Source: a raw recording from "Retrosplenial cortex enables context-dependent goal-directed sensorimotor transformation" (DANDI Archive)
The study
Thirsty head-fixed mice learn to lick for water within 1 s of a 3 ms single-whisker deflection, but only during one of two background noises, which alternate every 20 trials; licking after a 10 ms tone is always rewarded. The authors ask how context changes the flow of cortical activity from sensation to movement.

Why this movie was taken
It is one of many recordings collected during the task, not chosen for its content, and may be uneventful. Left dorsal cortex is imaged through the cleared skull; jRGECO1a (line inferred) is brighter when neuronal population calcium rises. One dF/F panel, -2.5% (black) to +9.8% (white), each pixel's 25th percentile subtracted. Anterior right, lateral up, midline at bottom; top right corner is outside the brain and can flicker. 0-29.85 s, 200 frames, 15 raw frames (100 Hz) averaged each; 27.8 µm pixels. Pink noise (whisker rewarded): whisker 2.9 s, tone 11.0 s, no-stimulus trials 18.4 and 26.1 s; no lick response in any. Other movements unlisted. Approximate positions (x,y %): whisker S1 (36,42), whisker S2 (34,26), auditory (26,18), tongue/jaw M1 (74,52), whisker M1/M2 (70,81), retrosplenial (43,90). Single cells unresolved; no haemodynamic, motion or bleaching correction.

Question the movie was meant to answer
Does cortical fluorescence change around each trial or between trials, where, and in what order?

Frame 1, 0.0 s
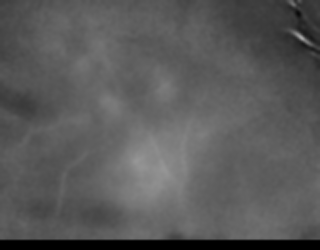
The dorsal cortex of an awake, thirsty mouse is idling between trials, with modest, uneven activity before any listed stimulus. Its sensory, motor and association areas are linked by long-range axons. From other work, a whisker deflection reaches whisker S1 and S2 through brainstem and thalamus, then recruits whisker motor cortex; if the mouse decides to lick, activity also grows in tongue/jaw motor cortex. A tone should first engage auditory cortex. Calcium enters neurons as they spike, so jRGECO1a reports the summed activity of many cells and their processes, slower than the spikes themselves. Pink noise makes the whisker deflection worth a lick here, yet this mouse will not lick in any trial, so the movie can test sensory responses and spontaneous activity without a lick response.

Now most areas sit slightly above their own low baseline. Calcium is highest in a broad patch medial and anterior to whisker S1, probably trunk and limb somatosensory cortex with neighbouring motor cortex, with weaker foci beside whisker S1 and further anterior. Posterior retrosplenial cortex is lower. This pattern may reflect spontaneous activity or an unlisted posture or limb movement. Surface vessels stand out as thin branches, so blood volume or slight brain motion could contribute to the signal.

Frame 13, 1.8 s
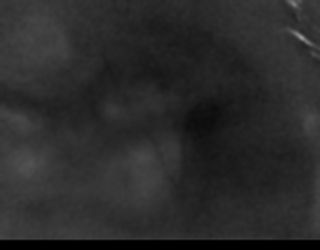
Before any stimulus, the cortex runs through a burst of spontaneous activity and then falls quiet. Calcium first peaks in the probable trunk/limb patch, then by 0.6 s rises at the anterior edge of whisker S1 and in the region between it and tongue/jaw M1. By 0.9 s a compact focus lies anterolateral to whisker S1, probably orofacial S1. By 1.2 s foci appear lateral to whisker S1, near auditory cortex and in posterior, probably visual, cortex, while whisker M1/M2 is also active. Sensory and motor whisker areas are known to be connected, so the pairing could reflect self-initiated whisking, but unlisted movement and internally generated activity cannot be separated.

The burst then ends unevenly: anterolateral cortex drops within about 0.3 s while posterior areas linger, and by 1.8 s most cortex is near or below baseline. Such quick, local changes favour neuronal calcium over slower blood flow, with the fall probably reflecting reduced spiking plus indicator decay.

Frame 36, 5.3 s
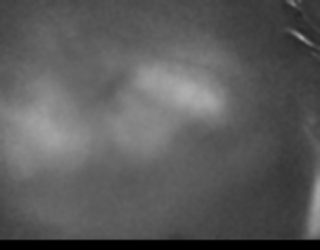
The whisker deflection at 2.9 s probably adds a focal volley to a cortex that is already becoming active. From 2.4 s, before any stimulus, calcium climbs in whisker S1, posterior and anterolateral cortex. Whisker S1 then jumps from about 1.4 to 3.1% within the 0.15 s that contains the deflection, as a compact focus that stretches into S2 by 3.0 s. This fits thalamic input reaching S1 and then S2. Whisker M1/M2 does not step up until about 3.5 s, so prompt motor recruitment is not shown.

Probable orofacial cortex falls from nearly 3% at 2.7 s to below baseline by 3.0 s. In trained mice a whisker deflection transiently suppresses orofacial cortex (PMC8285666), but here this region returns by 3.3 s, drops again at 3.6 s and fires strongly at 3.8 s, so a spontaneous swing is also possible. Whisker S1 fades by 3.2 s and rises again at 3.5 s. By 4.1 s most areas have quietened, though posterior cortex stays raised.

A second, larger wave then starts anterior to whisker S1 and in posterior cortex (4.7 s), peaks in probable orofacial S1 near 7% at 5.0 s and becomes an anterolateral band by 5.3 s. It comes too late for direct whisker input; self-initiated orofacial or forelimb movement is plausible. The sharp strip at the anterior margin is probably optical.

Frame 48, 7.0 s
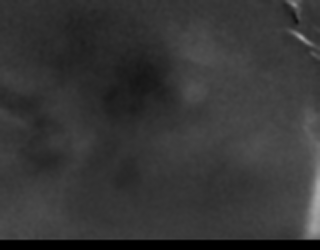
The anterolateral activity seen at 5.3 s shuts off abruptly, while posterior, probably visual, cortex stays active for about another 1.5 s, so the areas are not sharing one state. The probable orofacial and adjoining motor cortex falls below baseline by 5.6 s. Since the baseline includes ongoing firing, this suggests that spiking dropped below its usual level, perhaps through inhibition or loss of thalamic drive after a movement.

Activity then shifts forward in pulses. A focus at the whisker S1/S2 border (5.8 s) strengthens and extends anteriorly by 6.0 s, when whisker M1/M2 also rises slightly. Most of this fades at 6.2 s, and probable orofacial S1 then fires a brief pulse above 5% at 6.3 s that is largely gone 0.15 s later. A small focus further anterior and the trunk/limb patch follow weakly by 6.8 s. This could be a travelling wave or successive recruitment, and repeated small face or whisker movements could drive the pulses.

By 7.0 s most cortex is quiet, with cortex just anterolateral to whisker S1 lowest.

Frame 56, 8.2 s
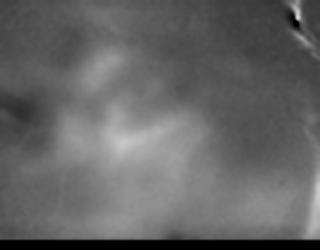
Posterior, probably visual, cortex first falls far below its usual activity, and then much of sensorimotor and medial cortex switches on together. The drop is clear by 7.2 s and deep by 7.5 s, but its extent varies until 7.8 s. That speed favours a local pause in spiking, through inhibition or a network down-state, over slow blood flow. Whisker S1 stays weakly raised from 7.5 s, so posterior silence is not cortex-wide. Probable orofacial S1 then brightens briefly at 7.8 s.

At 8.0 s, as that focus fades, the probable trunk/limb band medial and anterior to whisker S1, a focus near whisker S2, whisker M1/M2 and retrosplenial cortex rise in the same 0.15 s step, too fast to order. Whisker S1 climbs with them. Posterior cortex starts from its pause and lags, reaching only a modest level by 8.2 s, while tongue/jaw M1 stays low. With no stimulus, this fits a self-initiated body or whisker movement with arousal, rather than licking. The brain margin changes at about the same time, which hints at movement but also allows some motion artefact.

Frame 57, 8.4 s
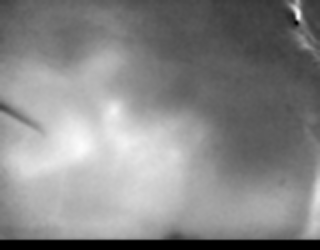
The spontaneous event that began around the trunk/limb patch now recruits posterior cortex, which goes from its deep pause to among the most active tissue in view. The last and largest step, of more than 5%, takes about 0.15 s. Calcium peaks posteromedial to whisker S1, probably in posterior parietal and anterior visual cortex, and continues as an arc toward the medial side of visual cortex. A compact focus sharpens in whisker S1, while the trunk/limb band and retrosplenial cortex also rise.

Peak activity has therefore spread backward from somatosensory cortex, although a common thalamic or arousal input reaching areas with different delays would look similar. Rebound from the earlier silence may add to the surge. Tongue/jaw M1 and anterolateral cortex stay low and whisker M1/M2 rises only moderately, from about 3.4 to 5.1%, so probable body movement with arousal still fits better than licking. This broad, rapid rise favours spiking over blood flow; the thin posterior dark streak is probably a vessel or something above the skull, not silent neurons.

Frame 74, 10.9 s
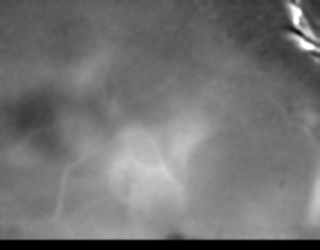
The spontaneous event now breaks into two rounds, the second centred on probable trunk/limb cortex. After the 8.4 s peak, calcium falls across most areas by 8.9 s, leaving the trunk/limb patch and a small whisker S1 focus. By 9.6 s these two and posterior, probably visual, cortex surge together, too fast to order. Posterior cortex then fades, while the trunk/limb patch stays high and gains an anterolateral lobe, possibly forelimb cortex, by 10.5 s. Such sustained firing fits a posture or limb movement. Tongue/jaw M1 rises only modestly.

By 10.9 s the trunk/limb patch is fading, though still well above its baseline, and posterior cortex has dropped locally to near its low baseline, probably through reduced spiking.

The dark posterior streak shifts, fades and finally vanishes, so it is probably a whisker or hair above the skull, not a vessel. Branching vessels stand out from 9.6 s, perhaps from a delayed blood-oxygen or volume change, or slight brain motion.

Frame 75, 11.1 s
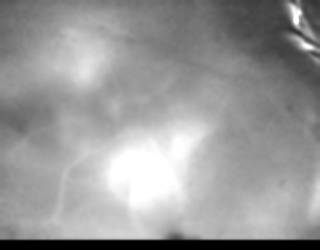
The tone at 11.0 s probably switches on auditory cortex. A broad patch over it, with its peak at the medial edge, rises within one 0.15 s step from only a faint focus. The location and timing fit a volley through brainstem and auditory thalamus, although a single trial cannot exclude coincidence.

In the same step, the fading trunk/limb patch surges past the top of the display range, along with its anterolateral lobe, so the two areas cannot be ordered. Such a strong response far from auditory cortex probably reflects a body or limb movement, perhaps a startle-like reaction to the sound, with sensory feedback adding to motor activity. A third round of the earlier spontaneous event is also possible.

Most other cortex rises modestly, including posterior cortex recovering from its low and medial frontal cortex, as arousal might produce. Whisker S1 keeps only a small focus, and tongue/jaw M1 rises only weakly, without a focal surge, in keeping with the absence of a lick.

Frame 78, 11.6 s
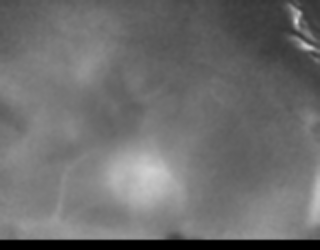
The response around the tone proves brief: calcium peaks across much of the cortex at 11.3 s, then falls quickly. Auditory cortex sharpens to its medial focus at that peak, fades by 11.4 s and is only faint by 11.6 s. This suits an onset volley to a 10 ms sound, with spiking falling soon after and indicator decay shaping the tail.

The trunk/limb patch and its probable forelimb lobe merge at 11.3 s, both beyond the display range, so their true peaks cannot be compared. The lobe then drops almost to its surroundings by 11.4 s, while the trunk/limb patch remains the most active area at 11.6 s. Two body-part areas may therefore be disengaging at different times, as in a brief startle-like limb movement followed by postural adjustment.

Posterior cortex declines gradually, and the small whisker S1 focus disappears. Tongue/jaw M1 loses its weak rise without a focal surge, so the sound has not engaged an evident licking command.

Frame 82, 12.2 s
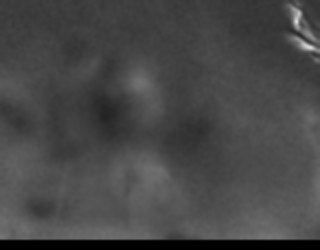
The cortex is disengaging after the event around the tone, while a small population anterolateral to whisker S1 becomes active on its own. The trunk/limb patch fades steadily, from about 6.5% at 11.6 s to 1.9% by 12.2 s, halving roughly every 0.35 s. That is near the 0.39 s half-decay reported for virally expressed jRGECO1a (PMC4846379) but slower than the 0.11 to 0.18 s of Thy1 lines (PMC6181368), so clearance after spiking falls and gradually tapering spiking both remain possible. Either fits the end of a probable movement. The faint auditory focus is gone by 11.8 s.

Probable orofacial S1 brightens as the rest dims, with a focus and an arc reaching anteromedially at 11.8 to 12.0 s. The arc has shrunk back by 12.2 s, leaving the focus. A small face or whisker movement could drive this, but tongue/jaw M1 shows no matching rise, so it is not evidently licking.

Whisker S1 sinks to around or below its low baseline, as do cortex anterior to it and, by 12.2 s, a posteromedial spot. Local inhibition around the active focus, or simply lost drive, could explain the neighbouring dips; the posteromedial one is too distant for the former.

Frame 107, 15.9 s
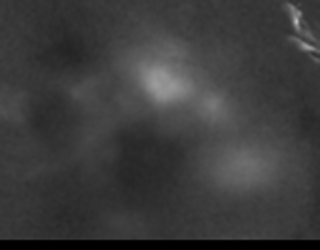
With no listed stimulus, face-side cortex alternates between brief activity and deep silence. Probable orofacial S1 keeps a focus to 12.8 s, then falls below baseline by 13.1 s as posterior, probably visual, cortex goes deeply quiet and the silence reaches whisker S1. Much of this lifts by 13.4 s, when a weak focus appears further anterior.

A second silence covers orofacial and anterior whisker S1 at 13.8 s, lifts in part at 14.1 s and by 14.3 s includes tongue/jaw M1, over a fifth of the imaged area. Shared inhibition or lost thalamic drive could cause it. The tongue/jaw areas then switch back on by 14.4 s, while the site active at 12.2 s stays silent to 14.7 s. Activity peaks at 14.9 s in tongue/jaw S1 at about 5%, with tongue/jaw M1 and the motor cortex anterior to it above 3%. Rebound, or an unlisted jaw or tongue movement, could produce this surge; no lick response is recorded.

The silent site recovers by 15.2 s, with brief foci around whisker S1. Orofacial S1 then fires at about 6% at 15.8 s and is still strongest at 15.9 s, alongside a smaller anterior focus and a frontal patch, while trunk/limb cortex is low. This favours self-initiated face or jaw movement over a body movement.

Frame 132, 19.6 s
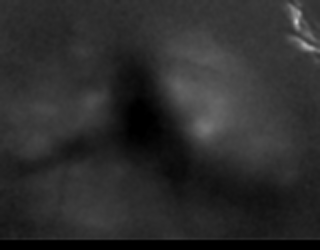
Spontaneous activity repeatedly recruits face-side cortex, peaks before the no-stimulus trial, then probably gives way to a deep pause in spiking. Probable orofacial S1, tongue/jaw cortex and a frontal patch surge together at 16.2 s. They collapse to a focus at the anterior edge of whisker S1 by 16.5 s, and most cortex is below baseline by 16.8 s. An anterolateral band builds from 17.1 s, strongest just posterior to tongue/jaw M1, and by 17.7 s calcium is up broadly. Vessels stand out modestly then, so blood volume or motion may add to that rise.

The border of whisker and orofacial S1 fires above 8% at 18.0 s and again at 18.3 s, both before the 18.4 s trial, so the trial did not start this. At 18.5 s this population and the one beside tongue/jaw M1 share the activity, and tongue/jaw M1 itself reaches about 4%. Both drop by 18.6 s, and the S1 side alone fires again at 18.8 s. Self-initiated whisker, face or jaw movement is plausible, even without a lick response.

Anterolateral cortex falls far below baseline by 18.9 s and posterior cortex by 19.1 s, leaving an arc of S1 foci and a weak frontal patch. By 19.6 s the pattern reverses: those regions recover while cortex at and anteromedial to whisker S1 goes deeply quiet, in a band reaching whisker M1/M2. Shared inhibition or lost thalamic drive could explain it.

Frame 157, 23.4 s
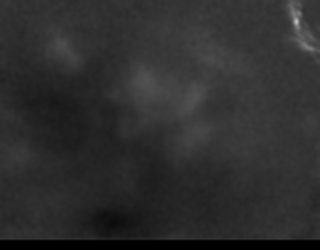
With no stimulus present, the silence leaves whisker S1 and a new, larger one spreads through anterolateral cortex, followed by a broad reactivation. Probable orofacial S1 fires again at 19.8 s, and by 20.1 s a band along whisker S1 and the cortex anterior to it has recovered. In the same step silence opens around tongue/jaw M1 and the cortex lateral to it. It lies below the display range by 20.3 s, covering over a fifth of the imaged area, and by 20.6 s extends back through orofacial S1 to the edge of whisker S1, which falls nearly 2% below baseline. The silence therefore moves backward from the anterolateral side. It again follows activity here, as at 5.6 and 13.8 s, so local inhibition, neuronal fatigue or lost thalamic drive are plausible.

Tongue/jaw M1 and frontal cortex recover first, by about 21.0 s, while probable orofacial S1 stays silent longer. A brief surge at 21.5 s engages anterolateral cortex, the region beside whisker S1 and posterior, probably visual, cortex, perhaps through rebound, arousal or movement.

This surge has ended by 22.2 s, leaving a posterior dip. After a weak rise at 22.5 s, foci develop around whisker S1, toward tongue/jaw M1 and near auditory cortex by 23.4 s, while retrosplenial cortex dips. With no tone, the auditory-side focus is probably spontaneous.

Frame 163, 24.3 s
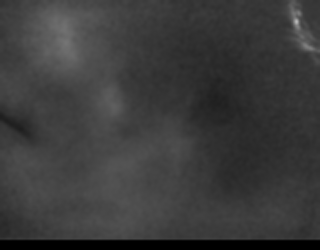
Without any tone, activity peaks first at anterior whisker S1, then in the auditory region and then weakly in medial cortex, so the cortex can produce staggered peaks on its own. Both the S1 foci and the auditory-side focus begin to rise at about 23.4 s. S1 peaks at 23.7 s and largely fades by 23.9 s as the auditory-side focus and posterior, probably visual, cortex grow. The auditory-side focus peaks near 4% at 24.0 s, then declines over 0.3 s. Because the onsets overlap, separate inputs with different time courses explain this at least as well as spread from S1 to auditory cortex. An unlisted or self-made sound is possible too. This focus builds over about 0.6 s, its fastest step about 2%, against a rise of over 4% in one step at the tone. It shows that the region can activate without a tone, but not that the response at 11.1 s was spontaneous.

The retrosplenial dip lifts after 23.9 s, and by 24.3 s medial parietal and probable trunk/limb cortex are modestly active, with a small whisker S1 focus. Cortex between S1 and tongue/jaw M1 falls quiet, again after earlier activity. The hair or whisker above posterior cortex reappears now, which supports a movement.

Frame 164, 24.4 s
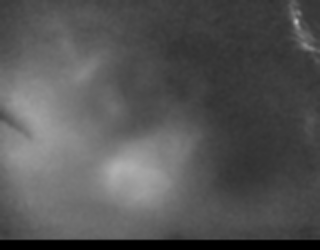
A spontaneous event now recruits probable trunk/limb cortex and posterior, probably visual, cortex together, within one 0.15 s step and well before the next no-stimulus trial. Calcium is highest in the trunk/limb patch medial to whisker S1, with a weaker lobe reaching anterolaterally, possibly into forelimb cortex. Posterior cortex rises broadly between this patch and the auditory region. The two cannot be ordered, but the modest medial activity at 24.3 s was probably the event's beginning.

The pairing resembles the surge at 9.6 s, and the displaced hair or whisker again accompanies it, which favours a posture or limb movement with arousal. Common thalamic or neuromodulatory drive is also possible. So rapid a rise suggests spiking rather than slow blood flow, though motion may contribute.

The auditory-side focus loses its distinct peak, leaving a small streak toward S2. Whisker S1 changes little, and tongue/jaw M1 and most frontal cortex stay low, so licking is not evident.

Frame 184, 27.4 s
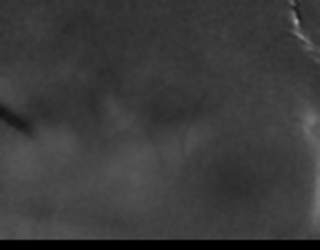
The spontaneous event peaks in probable trunk/limb cortex at 24.9 s, joined by the anterolateral lobe and small foci in whisker S1 and toward S2, then declines over about 0.6 s. Posterior cortex peaks earlier, at 24.6 s, and is already fading by 24.9 s. The patch-plus-lobe pattern resembles the one around the tone, so it can arise without sound, although the event at the tone was larger; a recurrent posture or limb movement fits both.

Activity then shifts to the face side: a focus at the border of whisker and probable orofacial S1 appears by 25.9 s, on a broad modest rise, and a second lies further anterior by 26.4 s. The first preceded the no-stimulus trial at 26.1 s, so the trial did not start this sequence. Tongue/jaw M1 shows no focal surge, consistent with no lick. Vessels stand out about 1 to 1.8 s after the peak, perhaps a delayed blood response contributing to that broad rise.

The trunk/limb patch returns weakly at 26.4 s and again at 27.2 s, each time to about 4%, with a small posterior rise between them, as if brief body adjustments continue. Both face foci fade by 27.0 s, and by 27.4 s most cortex is near its low baseline, probably as shared drive or arousal wanes.

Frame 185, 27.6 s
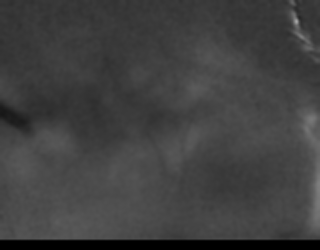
Face-side cortex begins a weak new rise within one 0.15 s step, while whisker S1 loses its last faint patch of activity. Calcium lifts by about 1% or less in probable orofacial S1 and tongue/jaw S1, with one small focus there, another more lateral and anterior, and a fainter one toward the S1/S2 border; the three cannot be ordered. Surrounding cortex toward tongue/jaw M1 brightens only diffusely, so nothing suggests a lick command. Whisker M1/M2 and retrosplenial cortex lift slightly too, while the trunk/limb patch and posterior cortex barely change.

A small self-initiated face or whisker movement could drive it, or spontaneous activity passing between connected areas. A rise this small could also include blood or motion signals. It comes about 1.5 s after the no-stimulus trial began, so a link to that trial is unlikely.

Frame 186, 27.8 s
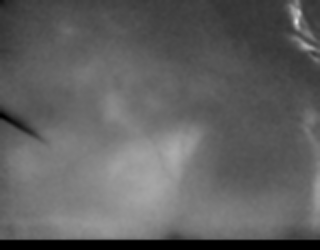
A new spontaneous event now engages body, whisker and midline cortex together, overtaking the weak face-side rise at 27.6 s. Within one 0.15 s step, calcium climbs across the probable trunk/limb patch and its anterolateral lobe, possibly forelimb cortex, and through retrosplenial cortex. Whisker S1, which had just gone quiet, rises by almost as much, more than 3%, with a small focus, and whisker M1/M2 rises by over 2%. Posterior, probably visual, cortex gains less. The areas that rise strongly cannot be ordered.

The patch-plus-lobe pattern recurs from 11.3 and 24.9 s, about 1.7 s after the no-stimulus trial began, and the hair or whisker above posterior cortex shifts again. A posture or limb movement with arousal therefore fits best, perhaps with whisking, although shared thalamic or neuromodulatory drive could also produce it. Tongue/jaw M1 rises little and the face-side foci lose their distinct peaks in a broader rise, so licking is not evident. The speed favours spiking over blood flow, with some motion contribution possible.

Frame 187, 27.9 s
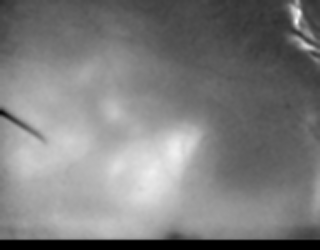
The spontaneous event now spreads backward and laterally: posterior, probably visual, cortex makes the largest gain, one 0.15 s step after the probable trunk/limb patch and its anterolateral lobe took the lead. Those two areas also keep climbing and remain the most active, so ongoing spiking is probably adding calcium faster than the indicator clears it. The body-first, posterior-next order resembles 8.2 to 8.4 s. Feedback from a posture or limb movement followed by arousal could produce it, as could a shared input arriving with different delays.

The whisker S1 focus strengthens, whisker M1/M2 gains a further 1.4%, and cortex toward S2 and the auditory region rises diffusely without a tone. Tongue/jaw M1 and the cortex just anterior to it stay low, so the recruitment is not cortex-wide and gives no sign of a lick command. The overlying hair or whisker shifts again, supporting movement, but the posterior rise extends well beyond its shadow.

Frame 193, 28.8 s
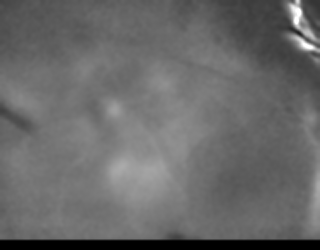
The spontaneous event peaks and then shuts down area by area, with the probable trunk/limb cortex the last to let go. The anterolateral lobe, possibly forelimb cortex, peaks at 27.9 s, and the trunk/limb patch and posterior, probably visual, cortex at 28.1 s. Posterior cortex fades over the next 0.4 s and the lobe drops at 28.2 s, while the patch narrows but still holds about 6.4% at 28.7 s, probably through continued spiking. This repeats the lobe-first, patch-last order after the tone, fitting a brief limb movement followed by postural adjustment.

The patch then loses about a quarter of its signal in one 0.15 s step by 28.8 s. In Thy1 lines jRGECO1a fluorescence halves in 0.11 to 0.18 s (PMC6181368), and the line is only inferred here, so a fall in spiking with ordinary clearance is enough and inhibition need not be invoked.

A small whisker S1 focus persists, a streak toward S2 comes and goes, and a faint probable orofacial focus appears by 28.8 s as anterolateral cortex recovers diffusely. Tongue/jaw M1 shows no focal surge. Vessels reappear, so delayed blood changes may contribute.

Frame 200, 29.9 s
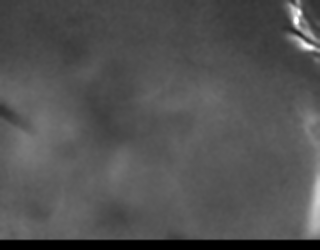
The spontaneous event fires a second round and then collapses almost everywhere, so the drop at 28.8 s was a lull rather than its end. First, weak foci and a diffuse rise bring in face-side and probable forelimb cortex by 29.1 s. The trunk/limb patch then surges to its peak at 29.3 s, and posterior, probably visual, cortex peaks one 0.15 s step later, as the patch is already falling. This repeats the body-first, posterior-next order of 8.2 to 8.4 and 27.8 to 28.1 s, in a second round as at 9.6 s. A posture or limb movement in two bouts with arousal fits, as does rhythmic shared drive.

Between 29.4 and 29.7 s the patch loses about 60% of its signal and posterior cortex over 40%, suggesting a rapid fall in spiking followed by indicator clearance. By 29.9 s weak remnants persist there, while whisker S1, a retrosplenial spot and cortex near the auditory area are close to their low baseline. Tongue/jaw M1 does not surge focally. Strong activity thus often arises between trials, which weakens stimulus attribution from single trials.

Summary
Sensory, motor and association areas of dorsal cortex exchange activity through long-range axons and shared thalamic drive; jRGECO1a reports their summed calcium. In this mouse, which makes no lick response, the cortex rarely stays idle. A spontaneous burst ends by 1.8 s. Activity is already climbing again when whisker S1, then S2, gains a focal rise at the whisker deflection (2.9 to 3.0 s). Orofacial pulses follow, up to an anterolateral surge at 5.0 to 5.3 s that gives way to local quiet.

From 8.0 s, probable trunk/limb cortex rises, with posterior cortex surging by 8.4 s and a second round at 9.6 s. Just after the tone, auditory and trunk/limb cortex rise together (11.1 to 11.3 s). Face-side cortex then alternates between deep silence (13.8 to 14.3, 20.1 to 20.9 s) and strong bursts (14.9, 15.8, 16.2, 18.0 to 18.8 s), some including tongue/jaw areas. Body-plus-posterior events recur around 24.4 to 24.9, 27.8 to 28.7 and 29.3 to 29.4 s, then subside. Self-initiated movement with arousal probably drives many of these, but behaviour was not shown.

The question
Partly. Fluorescence clearly changes both around and between trials. Whisker S1 begins to rise before the deflection, then jumps focally in the 0.15 s that contains it and spreads to S2, so a whisker response is probable; whisker M1/M2 shows no prompt step. Orofacial cortex dips by 3.0 s, as reported after whisker stimuli in trained mice (PMC8285666), but similar dips occur between trials. Auditory cortex brightens by nearly 5% in one step between 10.9 and 11.1 s, more than twice any other step there, so a tone response is probable, although trunk/limb cortex surges at the same time. Activity around the no-stimulus trials (18.4, 26.1 s) began earlier. Between trials, order is sometimes visible: body before posterior cortex (8.2 to 8.4, 27.8 to 28.1, 29.3 to 29.4 s), but both start together at 24.4 s and posterior cortex peaks first. S1, auditory and medial peaks are staggered at 23.7 to 24.3 s with overlapping onsets. One trial per stimulus, 0.15 s averaging and uncorrected blood and motion signals prevent firm attribution.

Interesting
1. Probable trunk/limb cortex and its anterolateral lobe repeatedly activate together (11.3, 24.9, 28.1 s), and after the first and last the lobe fades before the patch. This could reflect a brief limb movement, then postural adjustment. Recurrence: fairly sure; cause: unsure. Paw and body video, with somatotopic mapping, would test it.

2. Anterolateral cortex repeatedly falls below its low baseline after being active (5.6, 13.8 to 14.3, 20.3 s), and the last silence spreads backward from around tongue/jaw M1 to the edge of whisker S1 within about 0.5 s. Inhibition, neuronal fatigue or lost thalamic drive could explain this. The dips are clear and their speed and local extent favour spiking, but the mechanism is a guess. Recording interneurons, pyramidal cells and thalamus electrically, with haemodynamic correction, would separate these.

3. The auditory region peaks at 24.0 s without a tone, 0.3 s after anterior whisker S1, although both start rising together, and it builds more slowly than at the tone. It could reflect separate inputs, corticocortical spread, movement or a self-made sound. I am moderately sure of the peak order in this one event. Unaveraged 100 Hz frames, a microphone, face video and S1 silencing across many events would test it.

